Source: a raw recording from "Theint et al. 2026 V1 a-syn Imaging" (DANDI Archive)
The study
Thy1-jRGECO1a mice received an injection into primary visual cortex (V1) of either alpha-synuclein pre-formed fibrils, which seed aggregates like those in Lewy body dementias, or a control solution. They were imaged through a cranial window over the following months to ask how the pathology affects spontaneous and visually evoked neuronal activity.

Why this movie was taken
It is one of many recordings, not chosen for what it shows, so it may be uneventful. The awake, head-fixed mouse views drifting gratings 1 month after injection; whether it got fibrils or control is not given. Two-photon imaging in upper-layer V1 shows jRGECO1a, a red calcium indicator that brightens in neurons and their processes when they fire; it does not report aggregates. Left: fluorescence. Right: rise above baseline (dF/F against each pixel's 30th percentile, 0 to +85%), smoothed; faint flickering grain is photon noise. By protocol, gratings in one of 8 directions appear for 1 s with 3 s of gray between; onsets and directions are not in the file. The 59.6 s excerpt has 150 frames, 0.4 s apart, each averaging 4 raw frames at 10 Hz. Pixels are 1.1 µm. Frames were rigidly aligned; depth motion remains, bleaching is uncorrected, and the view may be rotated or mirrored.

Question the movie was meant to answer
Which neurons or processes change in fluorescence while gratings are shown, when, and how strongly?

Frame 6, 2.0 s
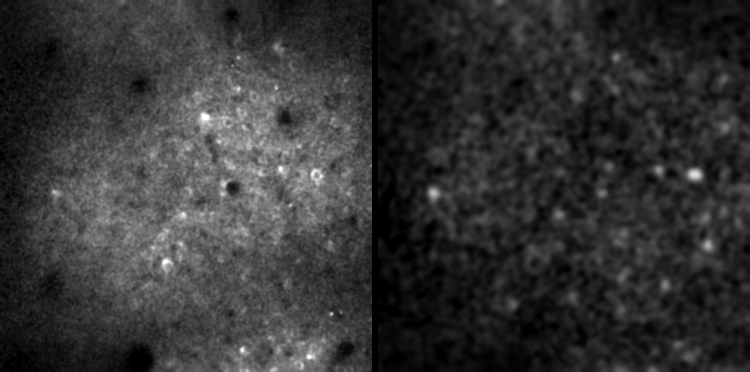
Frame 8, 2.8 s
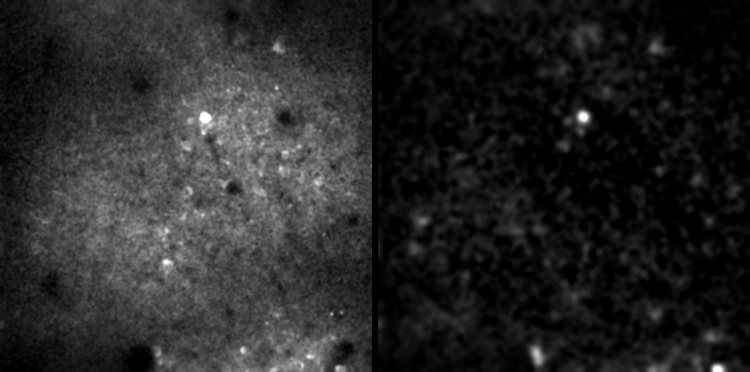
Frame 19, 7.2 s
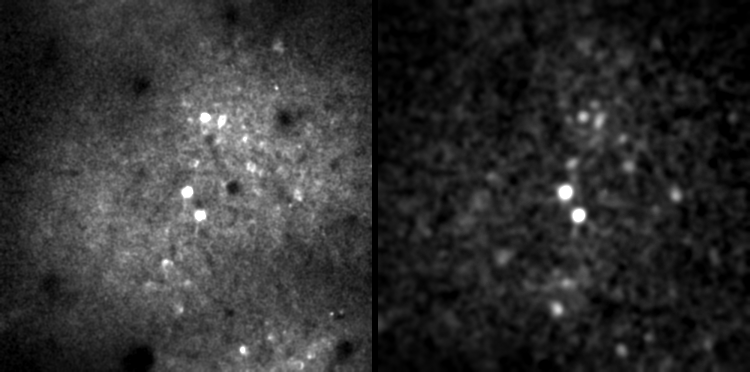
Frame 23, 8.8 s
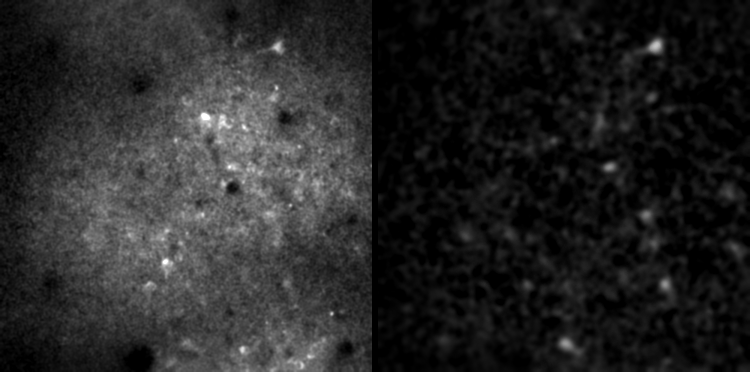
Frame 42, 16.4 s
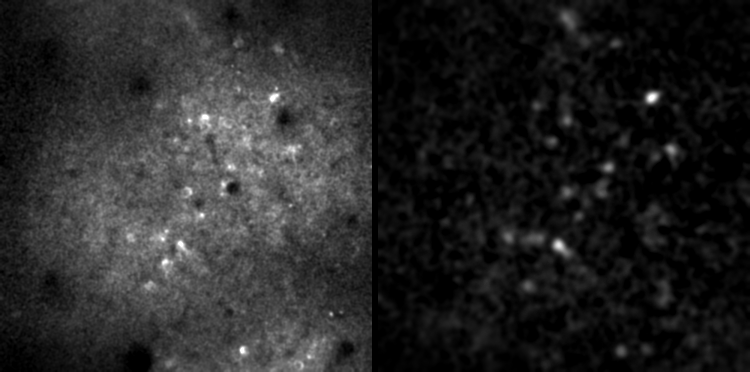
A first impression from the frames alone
Responses and skipped cycles appear to repeat after 32 s, one full set of eight 4 s gratings. From the frames and noted times, the soma below the upper-right gap fires at 2.0, 6.0, 10.0, 18.0 and 30.0 s, then weakly at 34.0 s and clearly at 38.0, 42.0 and 50.0 s. The first four have partners 32 s later, and most skipped cycles match too. A 7-cycle shift aligns much worse. The cell below-left of the lower bright soma pairs 11.6 with 43.6 s and 27.6 with 59.6 s. The upper-centre cell pairs 2.8, 6.8 and 10.8 s with 34.8, 38.8 and 42.8 s. Spots beside the central gap pair 2.0, 6.0 and 22.0 s with 34.0, 38.0 and 54.0 s. The protocol has eight directions at 4 s each, so I infer that directions may run in a fixed repeated order and the skips may be tuning. If so, relative tuning could be recovered without a stimulus log. Cautions: any 4 s rhythm gives some 32 s matches, less than one full repeat is available, and the times were picked by eye.

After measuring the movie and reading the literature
Grating responses: 32-second repeat not established here
Nerve cells in this mouse's visual cortex follow a 4-second rhythm that fits the gratings, and one hand-picked cell's hits and misses partly repeat after 32 seconds, but the population as a whole does not clearly do so; one of three other grating recordings does show such a repeat, as expected if its stimuli ran in a fixed order.

V1 neurons that prefer certain grating directions should answer some presentations and skip others. If eight directions run in one fixed order every 4 s, hits and skips should return after 32 s. The first reader thought they did. No stimulus log or full recording is available, so order and tuning cannot be tested directly.

The main population test went against the claim. Across 134 automatically found regions, whole-cycle similarity at eight cycles is not significant (p=0.19; 0.91 corrected over lags), and six cycles does best. A stricter look at 79 phase-locked cells gave p=0.118 in one version and 0.0125-0.047 over ten settings of another, with eight the best lag in 5 of 10. The main test finds planted repeats: all of those at weight 0.2 in every region, 88% at weight 0.6 in a fifth of them, but 57% in a tenth, with 12% false alarms. A strong shared repeat is unlikely; one in few cells is not excluded.

What was seen is the 4 s rhythm: 3.35-fold power at 0.25 Hz, against 0.87 and 1.05 in the same mouse before a black screen. Of four named places, one supports 32 s. The soma below the gap has correctly read times, r=0.74 at eight cycles and 6 of 7 matches, but p=0.093 once any lag may win, unpaired firing at 24.4 s, and a continuous trace that correlates better at 12, 20, 24, 36 and 44 s. Two others match in 4 and 3 of 7 cycles (p=0.36 each); the fourth is clipped and favours nine cycles slightly.

One of three other grating movies, rec_16235987, clearly repeats at eight cycles (p=0.001; corrected 0.008). rec_16235872 is suggestive and method-dependent, rec_16236049 negative. Two black-screen movies show nothing with all regions, though a subset of 8-10 regions in one gave nominal hits. The pair-consistency test, earlier taken as evidence against, has 3-23% power here and is set aside.

Processing could contribute in limited ways. Frames are not duplicated at any lag. Averaging four raw frames gives 0.4 s steps, ten to a cycle, which blurs timing but cannot by itself favour 32 s over 28 or 36 s (inference). The excerpt leaves only seven pairs of cycles, its main weakness. Clipping affects one cell. Removing whole-field brightness does not remove the weak excess; motion of single cells in depth remains possible.

Fixed direction order is ordinary practice (PMC8397766), as is randomising (PMC6448874). The source paper could not be opened. At most this concerns the protocol, not cortex or alpha-synuclein.

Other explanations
(a) Fixed repeated order with weak or few tuned cells: for, soma r=0.74, evoked-window p=0.0125-0.047, the clear case in rec_16235987; against, lag 6 beats lag 8 in the main population test; 0.3. (b) Block-random order with chance alignments: for, lags 6 and 11 as strong as 8; against, nothing decisive; about 0.3 and compatible with the selection account. (c) Depth motion or brightness: field mean 53-72 grey levels; regressing it out does not remove the weak lag 8; 0.1. (d) Repeated frames: no duplicates at any lag 1-110; smallest frame difference 7.85 grey levels, 8.44 at 32 s; excluded. (e) Slow state change: the upper-centre soma fades late, inflating its lags 8-9.

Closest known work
Nearest: PMC8397766, opened by passages: mouse V1 two-photon, 12 grating directions 'presented in order' for 8 repeats with gray between. Same: fixed repeated sequence. Differs: 12 directions, 2 s on and 4 s gray, GCaMP6s, order known. PMC6448874, opened: 8 directions in a pseudo-random order unique to each experiment, so fixed order cannot be assumed. PMC9981605, opened: random against rotating grating sequences change V1 gain; not a recovery of order. PMC11052719, opened, no grating passage. Left as new: only that an 8-cycle repeat can be detected without a log in one public recording, a protocol property.

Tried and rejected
Pair-consistency as evidence against a repeat here: r=-0.30, p=0.94, but its power in this movie is only 3-23% for injected weights 0.2-0.6, so its failure says little. It also gave nominal hits at wrong periods: rec_16236049 period 9 p=0.03, spontaneous rec_16236230 period 7 p=0.024. Shared sequence by rotating folded matrices: none with this movie (p 0.19-0.98 against grating movies); nominal hits for rec_16235872/rec_16236049 (p=0.016) but also for a grating/spontaneous pair (rec_16235987/rec_16236230, p=0.038), so the test is not specific. Common stimulus start: onset phases differ, 0.5, 2.4, 3.8, 0.1 s. Four grating movies combined: p8=0.005, corrected 0.041 on whole cycles, 0.0025 and 0.0245 on evoked windows; without this movie, evoked windows give 0.034 and 0.274. The whole-cycle combined value leans on rec_16235987. A generally much worse 7-cycle shift: true of the soma's cycle amplitudes, slight in its continuous trace.

